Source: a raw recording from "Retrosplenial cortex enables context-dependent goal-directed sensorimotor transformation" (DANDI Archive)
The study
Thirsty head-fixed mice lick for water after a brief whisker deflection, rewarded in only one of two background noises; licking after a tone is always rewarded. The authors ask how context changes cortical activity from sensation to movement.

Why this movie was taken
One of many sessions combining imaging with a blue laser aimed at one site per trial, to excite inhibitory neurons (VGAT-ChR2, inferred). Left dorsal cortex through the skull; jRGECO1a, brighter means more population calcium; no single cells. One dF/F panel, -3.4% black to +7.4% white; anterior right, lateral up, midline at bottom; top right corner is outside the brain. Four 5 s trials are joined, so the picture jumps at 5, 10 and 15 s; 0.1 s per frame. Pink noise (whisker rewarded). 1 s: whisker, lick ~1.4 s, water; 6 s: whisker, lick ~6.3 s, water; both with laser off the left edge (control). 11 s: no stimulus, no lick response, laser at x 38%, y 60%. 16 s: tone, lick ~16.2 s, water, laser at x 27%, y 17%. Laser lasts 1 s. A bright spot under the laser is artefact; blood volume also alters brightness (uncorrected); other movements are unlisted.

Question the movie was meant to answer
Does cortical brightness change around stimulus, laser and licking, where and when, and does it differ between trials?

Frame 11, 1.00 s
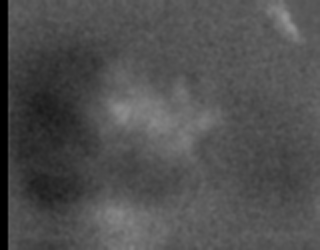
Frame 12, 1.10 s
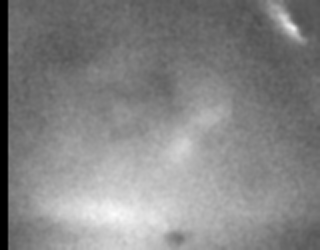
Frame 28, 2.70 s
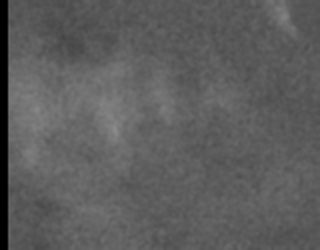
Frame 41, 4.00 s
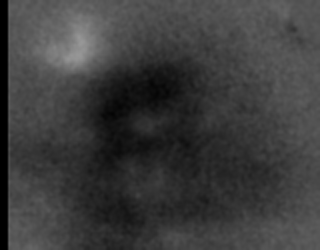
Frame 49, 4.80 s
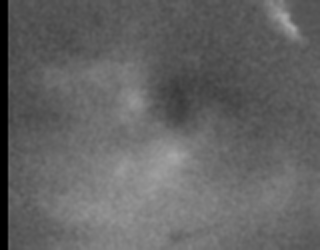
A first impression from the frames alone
The posterior midline strip is among the first areas to become strongly active when wide quiet lifts, whether a whisker stimulus, tone onset or laser offset accompanies the release. Seen: the strip flares at 1.0-1.1 s after the 0.8 s trough, at 12.5-12.6 s after the laser and at 16.0 s after the 15.7-15.9 s trough. A weaker rise occurs at 4.8 s. In trial two, where no deep trough came before the whisker deflection, the midline rise at 6.0-6.1 s is mild and limb cortex dominates. Inference: the burst may depend more on the preceding quiet state than on stimulus type, so retrosplenial cortex may be a favoured node for leaving a synchronized pause. If so, part of an apparent cue response in single trials is a release response. Arousal or movement shared by these moments is an alternative.

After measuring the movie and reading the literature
Midline flare is mostly the usual cue response
A strip of cortex near the midline of the mouse brain does light up early in this movie, but after cues it is among the fastest-rising areas in 7 of 9 trials with no quiet dip before them and in 3 of 5 with one, so the flares look mainly like the cue response the study already reports.

Tests needed but not possible come first: latency at 50 Hz, and regression on pupil and face movement. What causes the flares is therefore untested. The results concern two calcium mice and five short clips.

Seen: the posterior midline strip, probably retrosplenial cortex, flares strongly and early at two of the four cited moments, after the first whisker deflection (-0.6 to 6.3%) and the tone (-2.1 to 5.5%). At 12.6 s it trails visual cortex, and at 4.8 s it rises with limb cortex. In trial two it reaches 5.0% without a trough, though limb cortex dominates, as the first reader said.

The claim that release, rather than the cue, explains the flare is not supported. After cues, the retrosplenial ROI is among the three fastest-rising of twelve in 3 of 5 trials with a trough and 7 of 9 without; peaks average 4.5 and 4.3%. After uncued troughs it is in the top three in 3 of 9, with a mean rank at chance. Peak is unrelated to the pre-cue level over 13 trials; only the change is, as in other areas. Retrosplenial jumps often follow troughs (41% against 16%), but so do those of most areas.

Several results go the other way. Leaving out one trial with the laser near the strip, trough peaks are larger (5.4 against 4.3%, p 0.076), so a moderate effect on amplitude remains possible. The rank at 0.3 s after deeper uncued troughs tends to be early (p 0.058). After laser offset the strip is in the top three in 3 of 3 at 0.2 s (p about 0.03, uncorrected). In the tone trial it is 88-94% complete in the first 0.1 s bin, against at most 33% for retrosplenial cortex in ten other cue trials, with the laser on time. A release already under way is plausible there, but this is one trial.

The source paper reports early retrosplenial responses to both cues, which covers what stands. Additive mixing with ongoing activity is known in awake mice, and retrosplenial prominence in deactivation-activation events in sleep and anaesthesia. New would be only the laser-offset ranking, too few to claim.

Five-frame averaging cannot create flares this size but hides order below 0.1 s. The tdTomato mouse has a slower 2-4% midline rise with vessel outlines in both cued licking trials, so some non-calcium signal is likely; the faster, vessel-free PB188 flares suggest mainly calcium (inference).

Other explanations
Percentages are separate judgements; 2 concerns one trial, and 3 and 4 may contribute alongside the main explanation.
1. Retrosplenial-led release as a general rule: about 7%. For: tone trial; 099 laser offset (RSC and pMid lead); isolated strip bursts at 099 14.9 s and 093 11.1-11.25 s. Against: 3 of 9 uncued troughs in the top 3; better rank without troughs; most areas jump after troughs.
2. Spontaneous release overlapping the tone, 16.0 s trial only: about 35%. For: 88-94% in the first bin; a posterior lateral patch bright at 15.7-15.9 s. Against: one event; both comparison tones come from another mouse; wS1 also reaches 60-100% in its first bin, so a very fast evoked response is possible.
3. Arousal or movement with the cue, as a contributor: about 35%. For: licks at 0.2-0.4 s. Against: RSC responds in 061 at 11.0 s with no recorded lick. Untestable without video.
4. Blood, motion or stray light as main source: under 10%. For: the tdTomato strip begins rising 0.1-0.2 s after cue and laser onset, 2-4%, with vessels, much less in its two no-lick catch trials. Against: PB188 flares in this movie rise 3.6-7.6 within 0.1-0.2 s without vessel outlines. Two of three fall to near zero within 0.4-0.5 s; the third (6.1 s) decays more slowly, so decay alone does not exclude it. No haemodynamic correction.

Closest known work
Nearest: PMC13313688 (opened passages; source): same region, task and early RSC response to both cues. Differs: trial averages; no dependence on a preceding pause found.
PMC7096182 (opened, Karimi Abadchi 2020), nearest to the release idea: widespread deactivation then activation around hippocampal ripples in sleep and anaesthesia, strongest in RSC, earliest onset there by LFP. It cites Greenberg 2018 (not opened) for RSC as likeliest start of posterior-medial to anterior-lateral waves. Differs: state, method, no task.
PMC9876570 (opened): awake ripples, voltage deactivation strongest and fastest in agranular RSC. Differs: ripple-triggered, no cue.
PMC6510533 (opened): awake ongoing fluctuations, most bilateral near the midline, add linearly to visual responses. Differs: vision; RSC leadership not the question.
PMC11116703 (opened): RSC components dominate deep anaesthesia and are least when awake.
PMC5444901 (search result only): interneurons and up/down transitions.
Left as new: only the untested laser-offset ranking (3 events) and one fast tone trial.

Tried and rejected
Clock slip in the tone trial: rejected. Strip peak scaling with pre-cue level: not found, rho -0.16; trough against no-trough peaks p 0.36, but 0.076 after dropping 061 16.0 s, so weakly unresolved. Strip jumps enriched after troughs (p 0.0001): not specific. RSC lead between cues: none at 0.1 s. Trough threshold varied from -0.4 to -1.4: same conclusion, with a +0.3 s rank trend (p 0.058 at -1.0). Laser-on troughs (n=3): RSC mean ranks 3.7, 5.0, 5.3, not used for either side. Clipping in the strip: none at six frames. Corrected from my first draft: the size and decay of PB188 flares were stated too generally.
Could averaging or excerpting produce it? Not the flares (several %). But five-frame averaging can make unequal onsets look simultaneous and hides any order under 0.1 s; the per-pixel 25th-percentile baseline affects absolute levels, not rises; four trials per clip are a small, chosen sample; ranks depend on my ROIs and events are not independent.

